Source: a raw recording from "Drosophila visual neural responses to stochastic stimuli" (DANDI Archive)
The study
The authors altered ion channel expression in single cell types of the fly motion-detection circuit and imaged neurons in the optic lobe of living Drosophila by two-photon microscopy during visual stimulation. T4 (light edges) and T5 (dark edges) are direction-selective; T4 receives excitation from Mi1 and Tm3 and inhibition from Mi4 and CT1.

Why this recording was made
It is one of many, not chosen for what it shows, and may be uneventful. This female fly overexpresses the potassium channel slowpoke in Mi1; T4 and T5 carry GCaMP6f (brighter when calcium rises). Left: fluorescence, fixed contrast. Right: change from baseline (dF/F against each pixel's 25th percentile in this clip; black -45.5%, white +684.6%). The clip covers 0 to 59.69 s, the start of a longer recording: 195 frames, each averaging 4 raw frames, about 0.31 s apart at the stated 13 Hz (the series header says 3 Hz, taken to be an error). Stimulus type and times are not stored; horizontal stripes or uniform flicker are probably stray stimulus light. Frames appear already motion-corrected, so black margins and jumps can occur; one raw frame was moved back. Bleaching is uncorrected. Scale not recorded; the picture may be rotated or mirrored.

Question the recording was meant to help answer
Does altering ion channel expression in an input neuron such as Mi1 affect T4 and T5 responses to visual motion of different speeds, and if so how?

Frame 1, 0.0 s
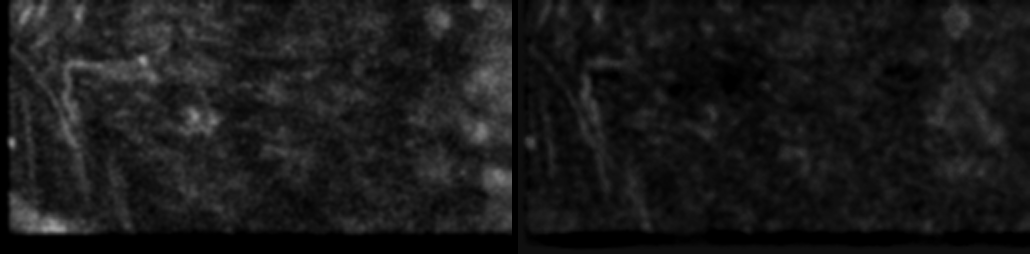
T4 and T5 are the fly's first strongly direction-selective neurons. T4 dendrites in the medulla compare light-edge signals from neighbouring points in space, with Mi1 and Tm3 exciting and Mi4 and CT1 inhibiting. T5 makes the equivalent comparison for dark edges in the lobula, using other inputs. Both types send axons to the lobula plate, where four layers each carry one preferred direction. Slowpoke is a calcium-activated potassium channel, so extra copies in Mi1 could speed its repolarisation or weaken its output. Either could shift the speeds T4 prefers, while T5, which lacks direct Mi1 input, offers a partial comparison if the two can be separated.

The neurons currently look quiet, with GCaMP6f dim and most of the neuropil close to its baseline on the dF/F side. A small cluster of terminals or dendrites in the close-up is bright in raw fluorescence but barely raised in dF/F, so its brightness mostly reflects resting calcium or dense labelling. Thin fibres at one edge are probably neurites, and rounded profiles at the opposite edge may be cell bodies. The fibres' modest dF/F rise, with darker tissue alongside, could be calcium or slight tissue displacement; one frame cannot decide.

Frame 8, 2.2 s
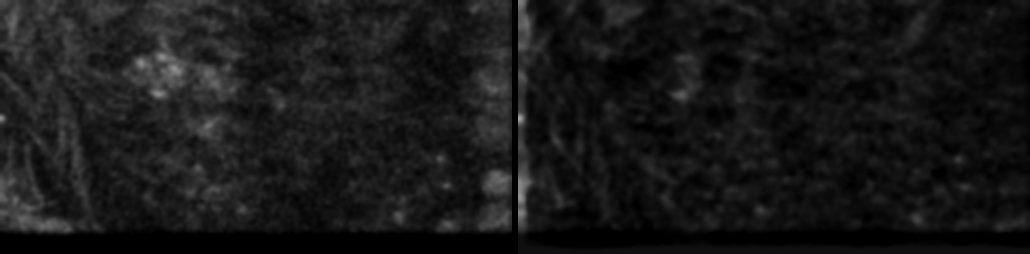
The T4 and T5 neurons still show no convincing calcium response. What changed is probably which part of the tissue lies in the focal plane, as the living brain shifts with muscle activity or breathing-related movement. The kinked neurite seen at the start fades within about a second, leaving differently arranged fibres, and a rounded profile that may be a cell body disappears. Between 1.8 and 2.2 s the bright cluster of terminals or dendrites dims while a neighbouring cluster becomes more prominent and small puncta appear near the possible cell bodies. Structures swapping like this, without a shared rise, fit movement in depth better than GCaMP6f reporting activity.

The neighbouring cluster's slight dF/F rise could be local calcium, but its timing matches the shift; the bright dF/F strip at the edge reflects a moving blank margin. The fibres' initial dF/F rise now looks more like displacement than calcium. Nothing here yet bears on slowpoke in Mi1.

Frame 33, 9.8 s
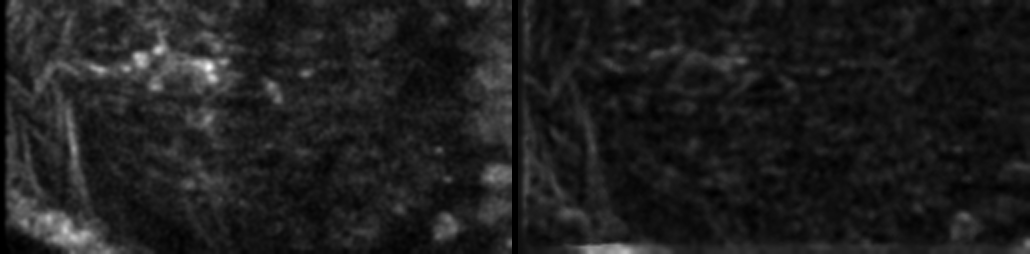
T4 and T5 still show no clear visual response; the brain appears to drift and then return toward its starting plane. The bright cluster of terminals or dendrites keeps much the same form until 7.4 s, apart from softening at 6.2 s. By 8.6 to 9.8 s a kinked neurite like the one seen at the start is back, joined to a row of bright swellings, probably varicosities or fine branches. A steep neurite nearby sharpens from 7.4 s, and the field margins shift over the same seconds.

This return supports the earlier reading of reversible movement. The neighbouring cluster's dF/F rise persists for about five seconds, then gives way to a different outline as the plane changes, so calcium is an unlikely cause. Some calcium in the brightening neurite cannot be excluded, but its dF/F rise is small. A rounded profile, probably a cell body, is visible again from 3.4 s as the blank margin recedes, so the earlier disappearance may have been partly cropping.

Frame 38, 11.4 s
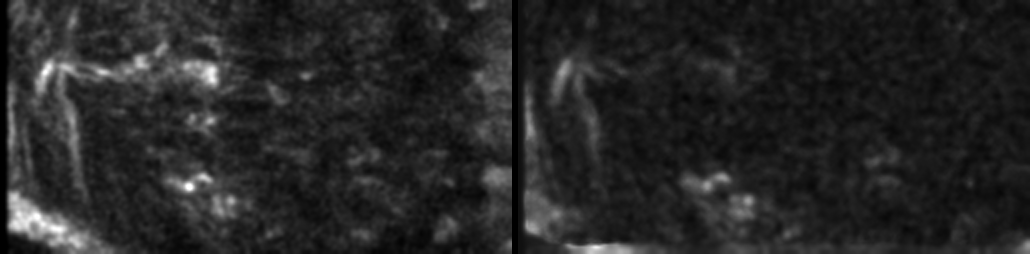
A few small groups of T4 or T5 processes now give the clip's first good candidate for a calcium response. Faint puncta and one bright elongated profile appear at 11.1 s. By 11.4 s that profile has gone, and two clusters further into the neuropil shine brightly, with a weaker group beyond them. Their dF/F rises by roughly a few hundred per cent, while the long-standing bright cluster keeps its form and barely changes.

Such local, successive brightening could come from a moving edge crossing neighbouring points in visual space, since T4 and T5 are arranged retinotopically. Without stimulus times this is a guess, and the puncta cannot be assigned to T4 or T5.

Movement still competes: from 10.8 s the kinked neurite strengthens and nearby thin fibres rearrange, suggesting a continuing shift in depth. That neurite may also carry calcium. Decay of the puncta while neighbouring structure stays put would favour activity.

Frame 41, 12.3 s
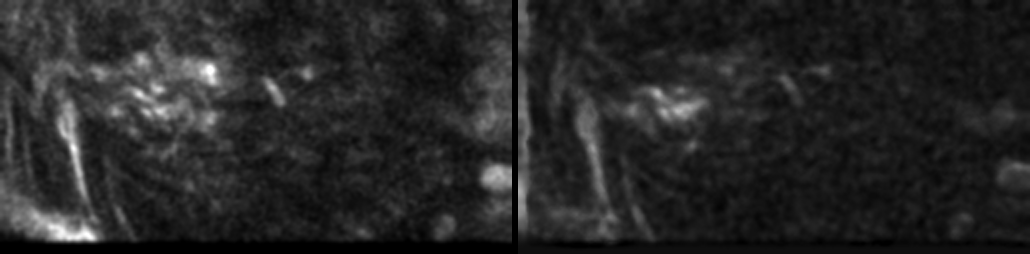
T4 or T5 processes now light up one group after another, the strongest sign of visually driven calcium so far. The active patch advances at a fairly steady pace from the 11.4 s clusters toward the long-standing bright cluster. Its outline changes at each step, so neighbouring processes are probably taking turns rather than one object sliding past. The first clusters are nearly dark by 11.7 s while the bright cluster stays put, meeting the test set earlier. A moving edge sweeping across retinotopically ordered neurons would produce this, though that remains a guess without stimulus times.

The neurites behave similarly: one brightens through 12.0 s and fades as its neighbour strengthens at 12.3 s, so some earlier fibre "rearrangement" may have been calcium rather than depth shift. Some movement persists, as the margins shift, and the turn-off is quick even for GCaMP6f. T4 and T5 remain inseparable, so slowpoke's effect cannot be judged.

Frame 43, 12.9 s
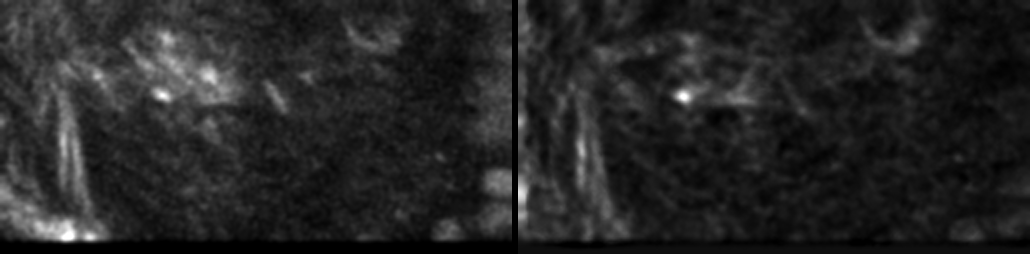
T4 or T5 activity reaches the level of the long-standing cluster just as the brain slips in depth, so the end of the advance can no longer be separated cleanly from movement. At 12.6 s the active patch is paler and more diffuse in raw fluorescence, but its dF/F still covers about as much neuropil as at 12.3 s and lies slightly closer to the long-standing cluster, continuing the same course. By 12.9 s it has broken into scattered spots, the brightest a compact punctum, probably a varicosity or terminal.

That punctum sits where a swelling was in focus from about 3 to 8 s, so refocusing probably brought it back. It is now roughly twice as bright as it was then, so calcium may add to it.

Other structures change over the same frames. The steep neurite resolves into two parallel fibres, the long-standing cluster loses its form and gains oblique strands, and a curved outline emerges far from the patch. Visual input to one retinotopic site would hardly rearrange all of these. The steady steps from 11.1 to 12.3 s came before most of this rearrangement, so it casts doubt mainly on the last step.

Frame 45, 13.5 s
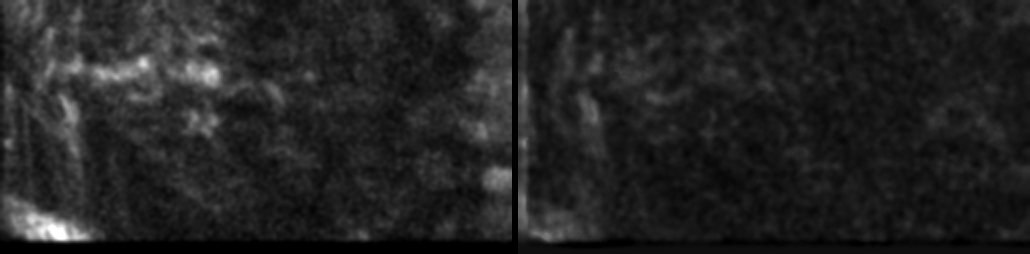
T4 and T5 are close to baseline again after the advance that began at 11.1 s, while the brain settles into a new plane. By 13.2 s the curved outline far from the patch has gone, the two parallel fibres have merged into one broader neurite, and an arched neurite leads into a row of swellings, much as at about 10 s. By 13.5 s the arch has broken up, while the long-standing cluster has a compact form again and the swellings form a nearly continuous band. These processes are bright in raw fluorescence but nearly flat in dF/F, as expected for structures that often occupy those pixels, so their brightness needs no new calcium rise.

The isolated punctum shrinks at 13.2 s and is lost by 13.5 s. GCaMP6f decay could do this, but its dF/F falls together with that of the fibres and the distant outline, which favours displacement. This supports a shift in depth at 12.9 s, while the earlier advancing patch, which moved steadily before that shift, is still best read as calcium. Slowpoke's effect remains untested here.

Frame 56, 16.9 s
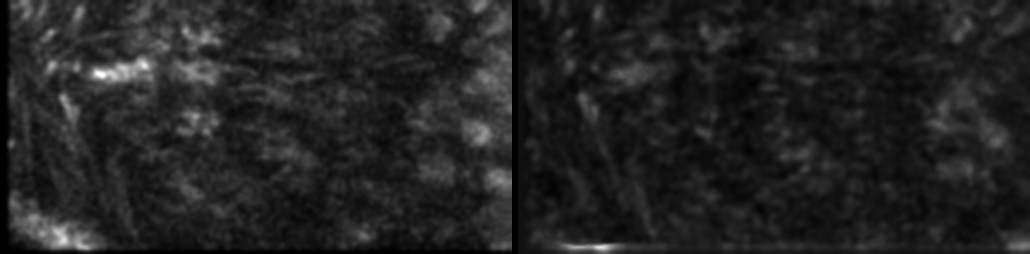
T4 and T5 remain near baseline, and the brain seems to drift slowly rather than make another abrupt excursion. From 14.2 s, fine, roughly parallel processes become clearer in the neuropil beyond the swellings. The steep neurite keeps its bright upper segment, but its lower part fades by 16.3 s as a second, fainter fibre becomes traceable alongside, first faintly at 14.8 s. Among the swellings, those nearer the neurites stay bright while the others dim. Such gradual exchange fits a tilted or deepening focal plane better than visually timed calcium.

Several rounded profiles at the opposite edge, probably cell bodies, become more distinct, and their region rises slightly in dF/F by 16.3 s. A slow somatic calcium rise is possible, but the margins shift over the same seconds, so displacement is the simpler explanation. The bright dF/F strip at the tissue edge marks a receding blank margin, not activity.

No patch like that of 11.4 to 12.3 s recurs, so that candidate response remains unrepeated.

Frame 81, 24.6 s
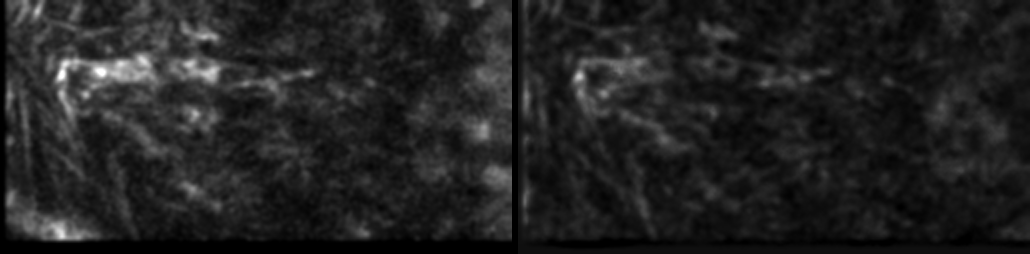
T4 or T5 processes stay near baseline until 23.4 s, then calcium again passes from one group to the next. At 23.7 s two compact puncta flare deep in the neuropil, the brighter reaching the display limit of about 680 per cent dF/F. By 24.0 s they have faded, and a branched group nearer the long-standing cluster is brightest. At 24.3 s the activity has become an oblique bar nearer still, and by 24.6 s that bar is dimming as the long-standing cluster brightens. The front takes about a second and follows nearly the same path, in the same direction, as at 11.4 to 12.3 s. A second edge moving the same way across retinotopically ordered neurons would produce this repeat.

The kinked neurite brightens from 24.0 s and the fine, beaded process from 24.3 s, so they may belong to active neurons, though no link can be traced. The surrounding tissue still resembles the plane held from 14 to 20 s, so refocusing explains little of the change. Before the bout the long-standing cluster keeps its elongated form, dimming at times.

Without stimulus times or speeds, slowpoke's effect remains untested.

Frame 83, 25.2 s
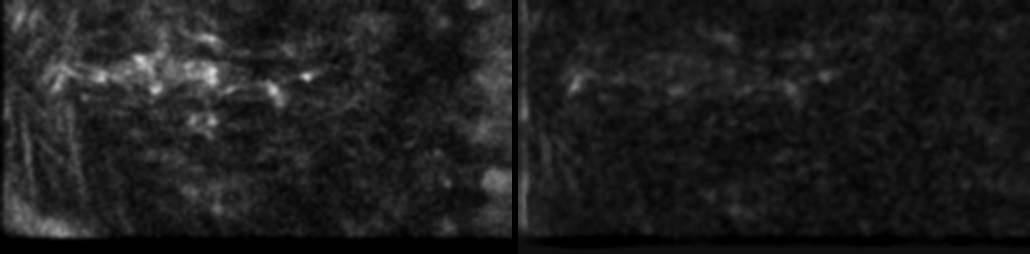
The calcium bout that began at 23.7 s ends at the long-standing cluster, and T4 and T5 fall back toward baseline. At 24.9 s the cluster is the brightest group, its dF/F up by as much as 300 per cent, while the oblique bar left behind by the activity is almost lost. The tissue around them is otherwise much as it was at 24.6 s, so the bar and the kinked neurite probably dim because their calcium clears rather than because they leave focus. By 25.2 s little dF/F remains anywhere.

Only then does the brain shift more clearly. A differently angled neurite leads into the swellings, two straighter fibres stand where the kink's lower arm had been, and the long-standing cluster breaks into separate puncta. The fine, beaded process remains traceable further into the neuropil, its brightest spots now more compact, so it probably lies nearly within the plane. dF/F also falls around the possible cell bodies, which fits a shift of the whole tissue following the response.

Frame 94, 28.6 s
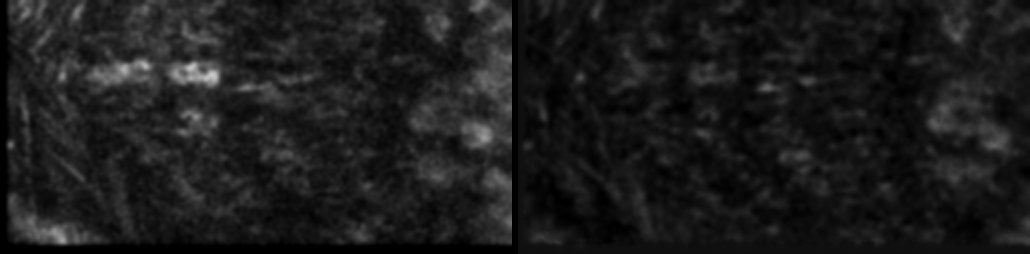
T4 and T5 show no clear visual response. Instead, the brain probably drifts slowly through depth, carrying neurites out of focus and likely cell bodies into it. The fine, beaded process stays bright at 25.8 s, loses its curved, swollen segment by 27.1 s, and survives as thin strands that have mostly faded by 28.6 s. Over the same seconds the long-standing cluster and adjoining swellings regroup into two compact blocks, and oblique fibres sharpen near the neurites at 28.0 s, then soften.

At the opposite edge, one rounded profile becomes distinct from 27.1 s and is larger and brighter by 28.6 s, with a faint neighbour beside it. Their dF/F rises, so slow somatic calcium is possible, but the nearby profile, already visible, does not brighten, and the margins shift throughout. Displacement, as at 16.9 s, is simpler. No activity passes from site to site, so slowpoke's effect on motion tuning remains untested.

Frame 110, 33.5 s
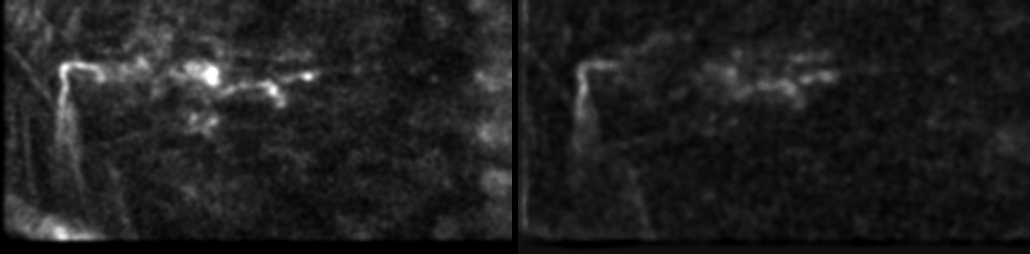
T4 and T5 stay near baseline until about 33 s, then a new bout of calcium activity probably begins. From 28.6 to 31.1 s the two compact blocks and the likely cell bodies hold their form, so the earlier drift had nearly paused. The curved segment of the beaded process re-emerges faintly at 32.0 s and sharpens by 32.6 s, as the margins shift and dF/F falls around the cell bodies, so some of what follows is refocusing.

At 33.2 s faint strips brighten beside the beaded process, on the side away from the small cluster. By 33.5 s the farthest of them have dimmed, while the curved segment and the long-standing cluster brighten, with dF/F up to about 300 per cent, and the kinked neurite is back. The curved segment keeps nearly the same shape as it brightens and the small cluster beside it barely changes, which favours calcium over movement alone.

The activity may be heading toward the small cluster, opposite to the two earlier bouts, but two frames make a weak sequence. Slowpoke's effect stays untested.

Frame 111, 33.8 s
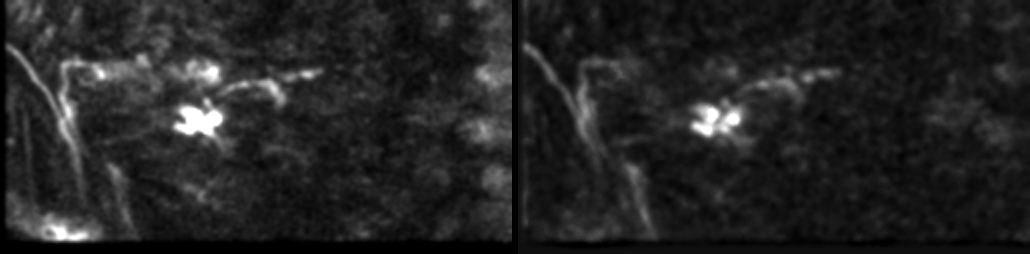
A compact group of T4 or T5 processes now gives the brightest calcium response so far. The small cluster beside the long-standing one, only faint in raw fluorescence at 33.5 s, flares within about 0.3 s, and its dF/F passes the display limit of about 680 per cent across a few separate lobes. These could be the varicosities or fine branches of one neuron, or of a few neighbours. GCaMP6f can rise this fast, and the beaded process alongside keeps its place and shape, which favours calcium entry over wholesale displacement.

The flare lies farther along the course begun at 33.2 s, so activity now seems to be moving away from the beaded process and the long-standing cluster, which both preceded it. A moving edge travelling opposite to the one suggested at 11 and 24 s could cause this, though that is a guess.

Movement may contribute: a second neurite sharpens and joins the steep one, a separate lower fibre strengthens, and the long-standing cluster's brightest spot dims. The sharpened fibres could instead belong to the active neurons, but no link to the cluster can be traced. Slowpoke's effect remains untested.

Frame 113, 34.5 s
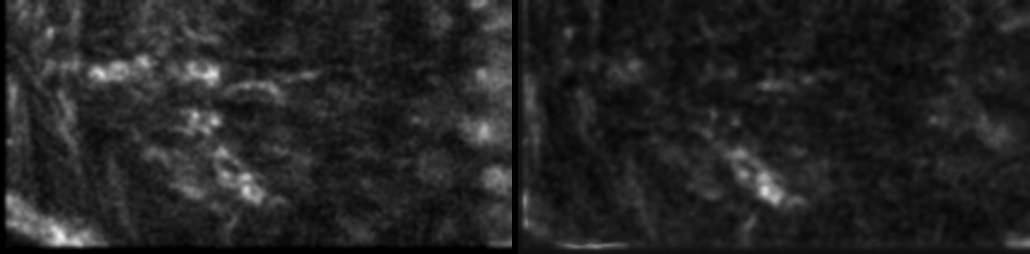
Neighbouring groups of T4 or T5 processes take turns raising calcium, as a moving edge crossing retinotopically ordered neurons would make them do. The group that flared at 33.8 s shrinks to separate lobes by 34.2 s, as a new punctum and a diffuse glow appear beside it. By 34.5 s its dF/F has nearly gone, yet its outline remains visible in raw fluorescence, and an elongated neighbouring group is now brightest. The long-standing cluster largely keeps its form. This is close to decay in place, which favours calcium clearing over loss of focus.

The sequence runs away from the long-standing cluster, opposite to the bouts at 11 and 24 s. It also follows a neighbouring strip of neuropil rather than retracing theirs. In other work, T4 and T5 neurons preferring different directions end in separate layers of the lobula plate (PMC5582866), so opposite edges driving adjacent layers is a good guess.

Tissue displacement still contributes: the steep neurites and the beaded process fade, the rounded profiles change, and the margins shift by 34.5 s. Without stimulus times or a control fly, slowpoke's effect remains untested.

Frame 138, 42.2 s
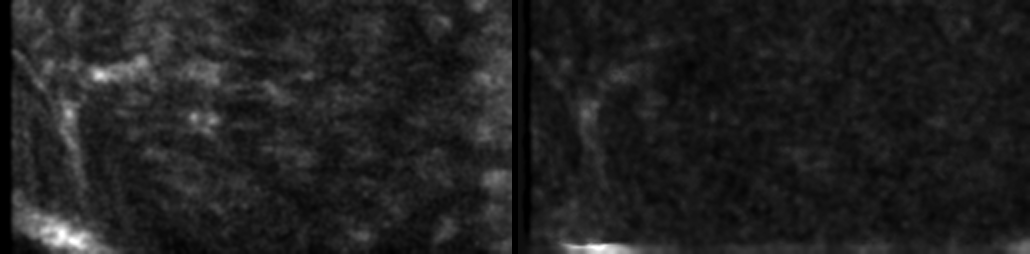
T4 and T5 activity takes one more step and then returns to baseline. At 34.8 s the elongated group has dimmed and weaker groups light up farther along the same course, away from the long-standing cluster; by 35.1 s dF/F is flat, so the whole passage from 33.2 s lasted under two seconds. The long-standing cluster and the small cluster that flared first keep their places and remain visible through 42.2 s with little dF/F. Losing the active groups while their neighbours stay in focus favours calcium clearance over displacement.

A separate, slower change follows. Fine branches beyond the long-standing cluster roughly double in brightness from 36.9 to 37.5 s, stay bright to 38.2 s and then fade, as the steep neurite also strengthens. Some calcium is possible, because the clusters hardly change, but nothing travels from there. By 39.7 s an oblique fibre joins the neurite in a Y, which softens and then partly returns, suggesting small depth shifts.

With no speed to compare, slowpoke's effect remains untested.

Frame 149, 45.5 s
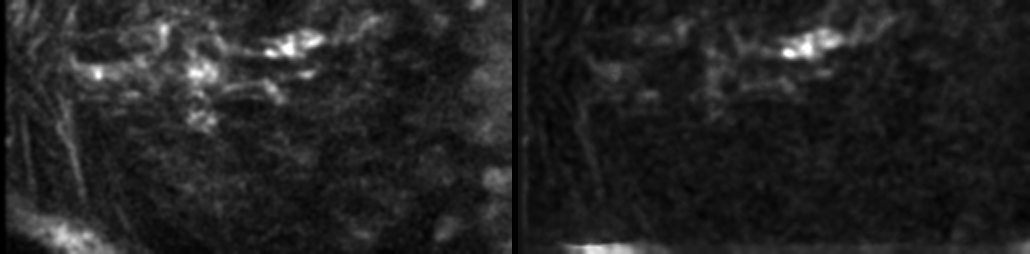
Another bout of T4 or T5 calcium activity begins at the field margin beyond the curved process. Thin processes there brighten at 45.2 s, and by 45.5 s the brightest signal is an elongated, lobed group slightly closer to the curved process, absent at 44.9 s. Its dF/F reaches the display limit of about 680 per cent within 0.6 s, fast but within GCaMP6f's range. A thin stalk joins it to a branching fibre, so these may be the swellings of one neuron or a few neighbours.

The curved process had emerged gradually from 43.7 s, as the neurites' Y sharpened and then faded, which suggests slow drift. It keeps nearly the same place at 45.5 s while the lobed group flares beside it, which favours calcium there. The weaker dF/F rise across nearby clusters could be an approaching front or shared input, but new fibres also sharpen and the margin shifts, so refocusing probably contributes.

The first step runs the same way as the bout at 33.2 to 34.8 s, toward the small cluster. Slowpoke's effect remains untested.

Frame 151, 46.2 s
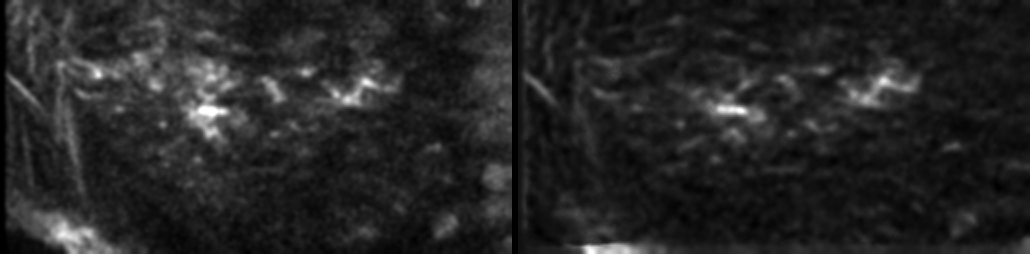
Groups of T4 or T5 processes take turns raising calcium as a front of activity moves on from the 45.5 s onset. The lobed group falls sharply by 45.8 s but keeps a dim outline in place, then is nearly lost by 46.2 s. As it fades, a cluster nearer the neurites flares, and a separate group farther into the neuropil rises more gradually to form a bright zigzag. The hooked end of the curved process stays put, which favours calcium turning on and off over wholesale displacement.

The two active sites lie at nearly the same level along the path of the front, and both advance together between 45.8 and 46.2 s. One extended edge could therefore drive both, in the same direction as at 33.2 to 34.8 s. Whether the sites are separate lobula plate layers or neighbouring columns cannot be told here.

Movement still contributes: the kinked neurite gives way to other fibres, an oblique fibre appears at the tissue edge, and the flaring cluster changes from lobes to a bar, perhaps through refocusing. Slowpoke's effect remains untested.

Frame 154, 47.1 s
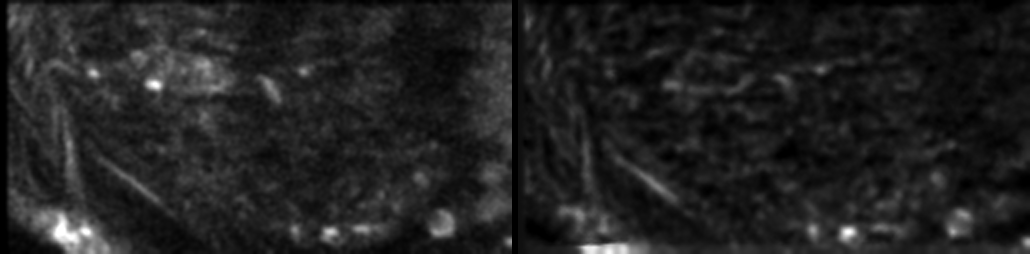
A fainter band of T4 or T5 activity travels on toward the tissue edge with the likely cell bodies, as the bright groups of 46.2 s switch off. By 46.5 s the bar and zigzag have dimmed, while weaker processes beside them, on the cell-body side, rise in dF/F. A small punctum still farther along peaks at 46.8 s, and a row of bright puncta appears near the tissue edge at 47.1 s. Meanwhile the hooked process, two or three swellings and the steep neurites hold position, which favours successive calcium rises over wholesale displacement.

The whole passage from 45.2 s takes about two seconds and keeps one direction, the same as at 33.2 to 34.8 s and opposite to the bouts at 11 and 24 s. A single edge crossing the receptive fields in order would produce it, though no stimulus time is recorded.

Depth shift still competes: an oblique fibre emerges at 46.8 s and remains at 47.1 s, and a rounded profile sharpens into a ring at 47.1 s, as expected of a soma whose nucleus largely excludes GCaMP6f. The edge puncta are new and could be refocusing too. Slowpoke's effect remains untested.

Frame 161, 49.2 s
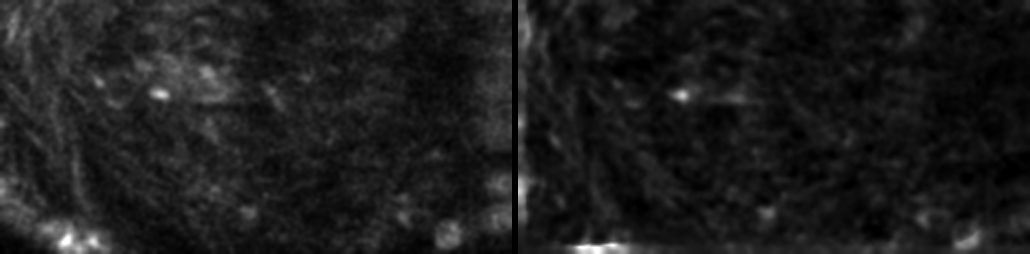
T4 and T5 return to near baseline by about 47.7 s, ending the activity that began at 45.2 s. The row of puncta near the tissue edge collapses by 47.4 s and is essentially gone at 47.7 s. The ringed soma beside it persists, as do the hooked process and several swellings through 48.9 s. This selective loss favours calcium clearance in the puncta. The oblique fibre fades with them; since it rose only as the activity passed, it may be a neurite of active neurons, though a loss of focus could do the same. A second steep neurite visible from 47.7 to 48.9 s suggests a small depth shift.

At 49.2 s the brain probably moves again: the soma and the swellings shift together, the margins change and the hooked process dims. One swelling's dF/F rises sharply, but it was already bright at 47.1 s, so displacement onto usually dimmer pixels is the simpler explanation. Slowpoke's effect remains untested.

